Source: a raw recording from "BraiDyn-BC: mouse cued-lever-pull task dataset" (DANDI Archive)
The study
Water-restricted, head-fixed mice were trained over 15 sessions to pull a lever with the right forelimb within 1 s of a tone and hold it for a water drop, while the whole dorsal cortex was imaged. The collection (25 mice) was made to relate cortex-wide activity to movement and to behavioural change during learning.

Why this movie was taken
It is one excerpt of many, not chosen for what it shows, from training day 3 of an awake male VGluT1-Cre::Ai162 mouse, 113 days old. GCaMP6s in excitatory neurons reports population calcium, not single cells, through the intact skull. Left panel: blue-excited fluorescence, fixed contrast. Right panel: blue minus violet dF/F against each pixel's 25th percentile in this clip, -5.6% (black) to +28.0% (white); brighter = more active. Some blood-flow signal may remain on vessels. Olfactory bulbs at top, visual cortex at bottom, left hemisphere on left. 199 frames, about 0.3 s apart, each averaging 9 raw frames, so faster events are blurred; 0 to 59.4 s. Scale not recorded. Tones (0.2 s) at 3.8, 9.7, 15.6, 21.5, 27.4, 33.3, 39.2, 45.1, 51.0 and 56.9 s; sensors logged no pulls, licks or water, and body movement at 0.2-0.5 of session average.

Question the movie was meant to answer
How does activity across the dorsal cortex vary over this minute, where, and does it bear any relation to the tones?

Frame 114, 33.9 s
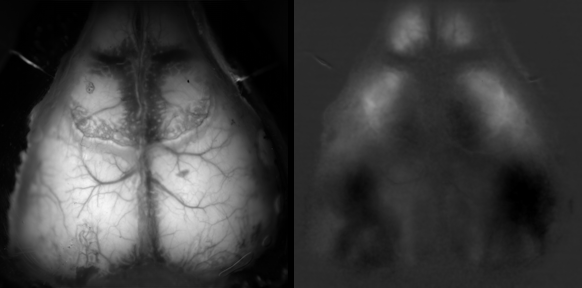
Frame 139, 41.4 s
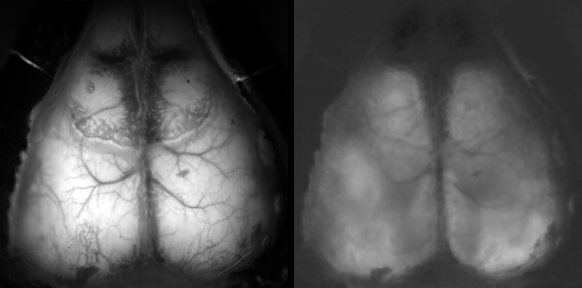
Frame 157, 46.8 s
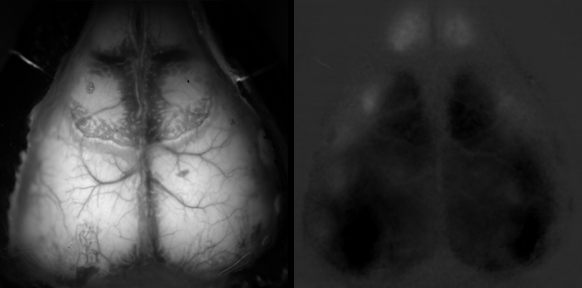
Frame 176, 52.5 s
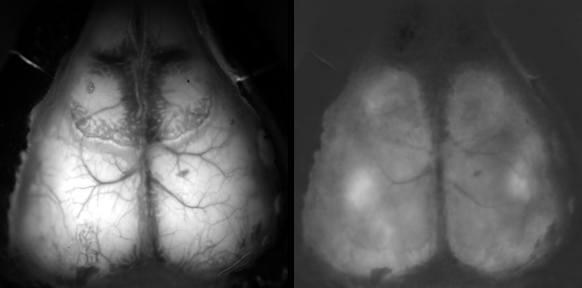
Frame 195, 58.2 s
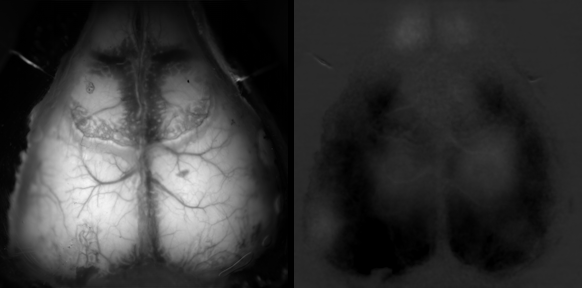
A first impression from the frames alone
Medial somatosensory islands drop out of consecutive global bursts. At 44.1, 45.6 and 47.4 s, two mirrored, fairly sharply bounded round areas stay low while surrounding cortex bursts, although the same areas were fully recruited at 42.9 s and rejoin by 52.5 s. Cortex-wide recruitment is therefore gated region by region for seconds at a time. Inference: withdrawn limb thalamic drive during stillness, or local inhibition. Symmetry and reversibility argue against a fixed optical defect.

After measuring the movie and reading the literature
Limb-movement cortex often sits out cortex-wide bursts
In one nearly motionless mouse, two mirrored patches of cortex that become active when the body moves stayed quiet in 9 of 28 bursts in which most of the cortex lit up, and joined in to varying degrees on the rest.

Limits first. The hole inside cortex-wide bursts was found in one mouse only: 9 of 27 such bursts here, 3 of 9 on day 8, 2 of 7 on day 13, and 0 of 35 in three other mice. Atlas alignment, paw video, raw violet frames and EEG were not available, so the area's name, the brain state and the mechanism are untested.

What is seen is clear. While this mouse sat almost still, its cortex produced large shared calcium bursts. At 44.4, 45.6 and 47.4 s two mirrored round patches in medial parietal cortex reached 0.3-3% while their surround reached 7-11%; at 42.9 s the same patches had reached 13-15%. The hole is in the blue channel alone, and dividing by the 42.9 s burst, which cancels vessels and the skull spot, leaves it. Nine-frame averaging acts on all pixels alike and the percentile baseline cancels in trough-to-peak rises; only a wave faster than 0.3 s could hide, and no lag was found.

It is softer than first described. Edges are graded, recruitment runs from 0.25 to 1.41 of the surround, and left and right agree (r 0.90). Three lows in a row are not convincingly beyond chance (p 0.07). The islands rank in the top 1.6% of mirrored positions, yet the dim lateral rim is low more often, and right visual and retrosplenial cortex vary nearly as much.

The identity of the patches is the clearest gain. In the same mouse on two later days, these fixed sites lie in the area most tied to body movement (r 0.83-0.86). They were low in 8 of 8 bursts in still bins and 1 of 12 in moving bins. Limb/trunk somatosensory cortex is a sound inference. In other mice my first correlations were circular; at the homologous site they are 0.06, 0.47 and 0.67.

Loss of limb drive in stillness is only part of an answer. This whole clip is still, and recruitment follows neither the load sensor (rho 0.03) nor the tones (rho 0.14); the sensor was slightly higher during the drop-outs. Low mean activity argues against a locally awake patch without excluding it. Inhibition, thalamic withdrawal and a local down-state cannot be told apart.

The source passages I read do not report this. The nearest opened paper, PMC10986998, shows limb cortex as the best marker of moving versus resting; variable global waves (PMC5401891) and local sleep (PMC6342525) are also known. What is left as new is the mirrored limb hole within bursts, in one mouse.

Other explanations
1. Blood-flow or violet-subtraction artefact: contradicted; the hole is in blue alone and the implied violet difference is too small. Raw violet was not seen. About 3%.

2. Fixed optical defect, vessel or skull spot: contradicted by full recruitment at 42.9 and 52.5 s and by symmetry. A vessel crosses the left island and a spot lies on the right one; dividing by the 42.9 s burst removes static gain and the islands remain. About 2%.

3. Averaging, projection or excerpting: nine-frame averaging can blur a fast wave or make a short burst look smaller, but it acts on all pixels alike; no lag was found at 0.3 s, and waves faster than that are unresolved. The 25th-percentile baseline is an offset and cancels in trough-to-peak rises. The one-minute excerpt limits burst counts. About 5% that a fast wave accounts for it.

4. Local desynchronised, wake-like patch: island fluctuations are 0.46-0.48 of the annulus in the window and stay above surround in some troughs (46.5-46.8 s), which is for it. Mean level is low (-0.8/-0.9 versus clip means 2.5/2.7) and below surround at 45.0 s, which is against. The load sensor was slightly higher (0.4-0.5) at 44-48 s than just before (0.2-0.3), which mildly favours it. About 15%.

5. Local inhibition, down-state or refractoriness: untestable here with excitatory population calcium. About 20%, overlapping the best explanation.

6. Tone effect: no relation to time since tone (rho 0.14, p 0.49).

7. Ordinary regional variability: participation CV at the islands is 0.31-0.32, frontal and barrel 0.13-0.18, but right V1 0.30 and right retrosplenial 0.29. Not excluded.

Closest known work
Nearest: PMC10986998 (opened in part). Cortex-wide calcium imaging; somatosensory forelimb and hindlimb areas contribute most to decoding locomotion versus rest. Same: limb S1 marks moving versus still. Different: no drop-out from cortex-wide bursts in the passages read. Left as new: the mirrored hole inside bursts at rest, graded and burst by burst, in one mouse.

PMC5401891 (opened in part): global voltage waves recruiting at least 50% of cortex, from anaesthesia to awakening, sorted into motifs. Same: large events of variable extent. Different: sedated mice, propagation motifs, no limb hole in the passages read.

PMC6342525 (opened in part): local sleep in mouse sensory cortex under thalamic reticular control. Same: area-specific slow rhythms and a candidate mechanism. Different: LFP, genetic, NREM sleep.

PMC12358812 (opened in part): mesoscale GABA imaging in wake and sleep. Different: inhibitory sensor, no burst-level limb hole found.

PMC4686423 (abstract opening only): TRN activation induces spatially restricted slow waves; a lead.

PMC7026117 (abstract opening only): spontaneous regional depolarisations in limb and barrel cortex; the converse event.

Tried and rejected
Violet or blood-flow account, saturation, duplicated frames, static optical gain, lag, tone timing and small movements within the clip were tested and none explained the islands. Not supported: a seconds-long gate (p 0.07; serial correlation -0.001), an all-or-none gate (ratios graded 0.25-1.41), sharp edges, and uniqueness of the islands (right V1 and retrosplenial vary nearly as much; the dim lateral rim is low more often; visual cortex itself drops out at 24.0 s). Generality across mice is not supported for cortex-wide bursts (0 of 35). Whole-map correlation between the day-8 pull map and the island map was only -0.40. My earlier rho of 0.73-0.85 for other mice is circular and is not used as support.

